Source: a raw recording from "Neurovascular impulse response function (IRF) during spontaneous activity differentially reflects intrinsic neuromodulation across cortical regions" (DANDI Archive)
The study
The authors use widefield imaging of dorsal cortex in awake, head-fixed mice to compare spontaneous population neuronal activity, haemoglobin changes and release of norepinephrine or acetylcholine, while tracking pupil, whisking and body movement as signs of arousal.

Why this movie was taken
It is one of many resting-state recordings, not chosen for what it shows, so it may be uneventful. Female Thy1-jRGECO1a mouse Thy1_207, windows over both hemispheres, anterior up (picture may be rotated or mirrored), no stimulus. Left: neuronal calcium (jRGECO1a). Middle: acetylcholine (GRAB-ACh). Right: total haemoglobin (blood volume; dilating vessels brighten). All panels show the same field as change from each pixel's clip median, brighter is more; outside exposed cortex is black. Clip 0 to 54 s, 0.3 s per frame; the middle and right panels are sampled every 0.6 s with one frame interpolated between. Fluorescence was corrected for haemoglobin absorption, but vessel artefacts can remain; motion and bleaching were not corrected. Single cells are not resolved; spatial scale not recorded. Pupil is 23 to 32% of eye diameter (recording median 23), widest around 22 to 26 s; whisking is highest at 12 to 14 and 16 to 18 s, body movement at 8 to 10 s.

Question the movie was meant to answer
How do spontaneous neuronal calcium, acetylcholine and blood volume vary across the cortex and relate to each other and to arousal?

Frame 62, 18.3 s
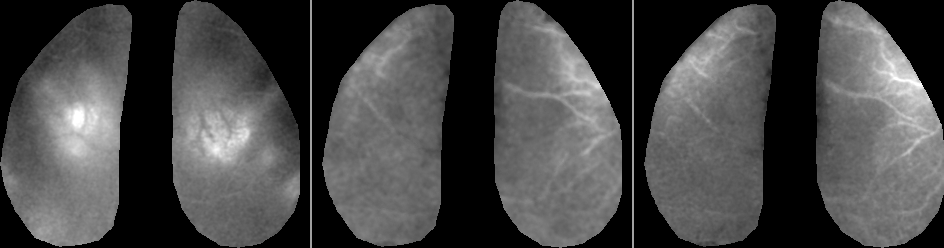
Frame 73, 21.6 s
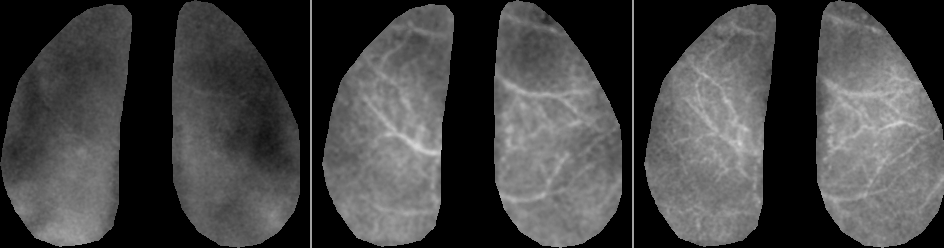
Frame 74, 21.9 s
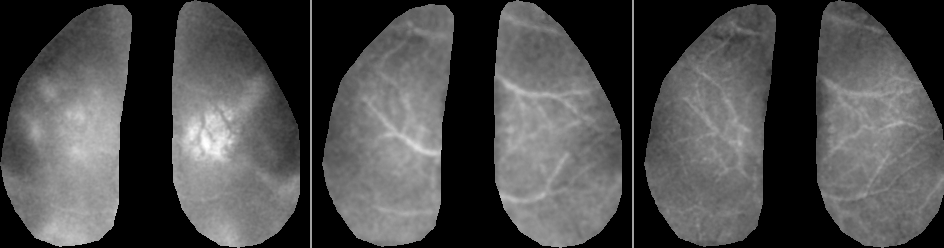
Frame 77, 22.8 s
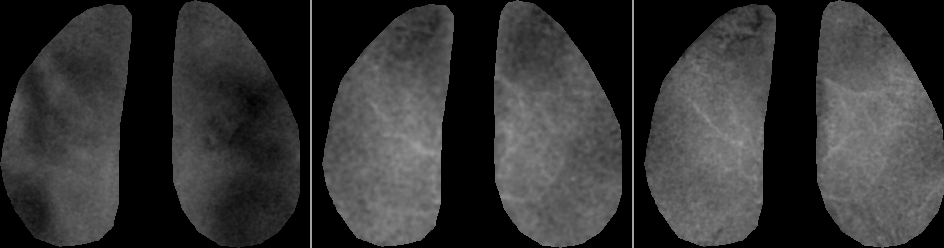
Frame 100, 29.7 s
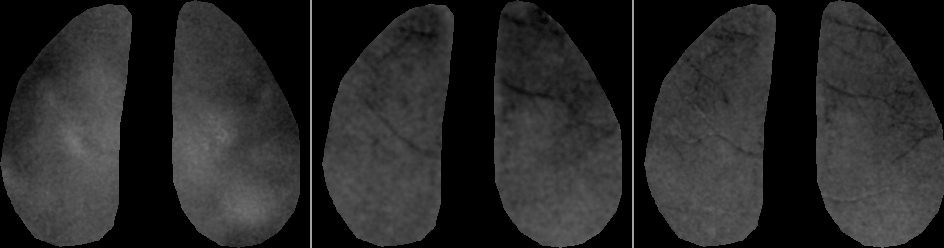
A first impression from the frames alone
Similar patch bursts fill local vessels around 18-22 s but not after 32 or 42-48 s. Seen: bursts at 18.3 and 20.7 s are followed about 0.9 s later by central blood-volume gains and fine arterial filling. The bursts at 32.1, 42.3, 45.0, 46.2 and 47.7 s have no clear focal filling, and blood volume is low across cortex at 43.2 s, 0.9 s after one of the strongest. Known: neurovascular coupling can vary with arousal and neuromodulators. Inference: vessel tone, or a signal such as norepinephrine that is not imaged here, may gate the response. Other options are vessels still responding to earlier bursts, masking by cortex-wide pressure or breathing swings, or later bursts that were too short to summate. The same tissue serves as its own control, so this is the observation closest to the study question.

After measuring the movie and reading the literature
One long burst filled vessels; brief flashes varied
In one mouse, blood volume in the central cortex rose clearly during a single four-second run of strong neuronal activity and only weakly or not at all around briefer flashes before and after it, so the movie gives no good evidence that the vessels were later switched off.

First, what could not be tested: norepinephrine was not imaged, and the full 10 Hz recording needed for properly matched bursts was not available. What follows rests on one run of bursts in one mouse.

When cortex becomes active, its arteries dilate about a second later. The first reader saw bursts at 18-22 s fill local vessels but those at 32 and 42-48 s not, and suggested that vessel tone or norepinephrine gates the response.

The early filling is real: fine arteries brighten on both sides, and blood volume relative to surrounding cortex rises by about 1 uM. The late absence is only partly real. Against noise from 49 quiet times, 2 of the 5 named late bursts are followed by a small rise in patch plus mirror, though 0 of 5 are in the right patch alone. Of isolated bursts, 3 of 5 late but 0 of 2 early ones exceed noise. So responses do not simply disappear with time.

Nor are the bursts similar. The early event lasts about 4 s and carries 12.2 %.s of local calcium; the 42.3 s flash carries 1.3 and the whole 41.4-48.6 s series 5.4. A response function fitted to 16-31 s predicts late changes of only 0.36 uM in total range. At matched drive, isolated events here have a mean of +0.08 uM (5 of 7 positive), not separable from two other movies of the same mouse (11 of 12 positive). Unequal input plus noise is the best account.

It is not complete. Gain outside the run is 0.12 against 0.31 within it (P 0.008), and lower still in the right patch; the mirror does not differ significantly (P 0.24). Gain outside the patch areas also falls late. But gain is low before the run as well as after, which suits an effect of duration or size better than a late gate, and in another movie of this mouse the order reverses. Coupling is also best while the pupil is dilating to its widest.

Data handling contributes. Calcium keeps every third frame and HbT every sixth, with no averaging stated, so brief events are poorly measured; thinning calcium further changed brief-event gains but not the run's. Clipping inflates the early gain slightly. The 43.2 s dip, 1.8 uM within 0.6 s, resembles other cortex-wide steps (15 of 90 above 1 uM), probably breathing, pressure or aliasing (inference).

Slow, near-linear coupling is known in awake mice (PMC10592480; PMC9235295), as are pupil-linked global blood swings (PMC4922613). The source abstract reports arousal-dependent coupling. Only an unproven patch-specific difference would be new.

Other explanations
1. Supralinear or duration-dependent coupling, or a right patch whose flashes have little vascular effect (about 20%). For: low-high-low gain in the right patch (0.08, 0.29, 0.09) and rejection of a single gain (P 0.008). Against: the largest event in rec_16137743 has lower gain; mirror gain is not significantly different; sparse sampling weakens brief-event gains.

2. Vessel tone or norepinephrine gates late responses (about 10%). For: lower late gain, and a fall outside the patch areas from 24 to 32 s, around and after the widest pupil. Against: isolated bursts before the supposed switch also fail (0 of 2) while 3 of 5 late ones exceed noise; coupling is best while the pupil is dilating; the mirror is spared; gain-pupil correlation ranges from -0.41 to +0.60 across 6 movies. Not testable here: norepinephrine was not imaged.

3. Breathing, pressure or sampling noise alone (about 7%). It probably explains the 43.2 s dip, because HbT taken every 0.6 s can alias breathing and heart rhythms (inference; PMC10592480 filters these out). It does not remove the difference in burst size.

4. Vessels still responding to the earlier run (about 3%). Local HbT has mostly fallen by 26 s, though it stays above its pre-18 s level.

5. Motion, focus or imperfect haemoglobin correction: vessel edges flip in the acetylcholine panel, so single frames may be affected. This cannot explain a 4 s bilateral rise. Motion was not measured.

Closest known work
PMC10592480 (opened), nearest: wide-field neuronal calcium and HbT in spontaneously behaving awake mice; linear convolution with a gamma-shaped response, loss of fast neural information, breathing and heart signals filtered out below 0.25 Hz. Same preparation type and principle. Differs: no matching of single bursts. What would be left as new is only the patch-versus-mirror, run-versus-flash difference, which is unproven.

PMC9235295 (opened): awake mice; ultrasound blood signal predicted by one linear filter about 3 s wide, coherence at chance above 0.32 Hz. Differs: spikes and ultrasound.

PMC4922613 (opened): local plus large global haemodynamic parts, the global one correlating with pupil. Differs: visual stimulation, no calcium.

PMC3488699 (opened): evoked HbT size depends on ongoing fluctuations. Differs: anaesthetised, evoked.

PMC11177117 (opened): imaging system with the same sensors; methods.

PMC12516802 (opened): review of norepinephrine and the neurovascular unit; plausibility only.

PMC7758068 (abstract only): coupling differs between sleep and wake.

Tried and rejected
Claim in my first draft that short flashes 'do not' fill vessels: withdrawn, since 3 of 7 isolated bursts exceed noise. Claim that one linear gain explains everything: narrowed (P 0.008 against). Posterior or unreferenced HbT: unstable, dominated by global swings and anterior drift. Event-triggered late average: effect below noise. Gain against pupil: sign inconsistent across movies. Gain against calcium variance: rises together here (0.65) and in rec_16137759 (0.64) but not in the same-mouse movies. Inflating clipped pixels: early gain falls only to 0.27. Not run, because the data are absent: full 10 Hz recording, oxy- and deoxyhaemoglobin, norepinephrine in this mouse.

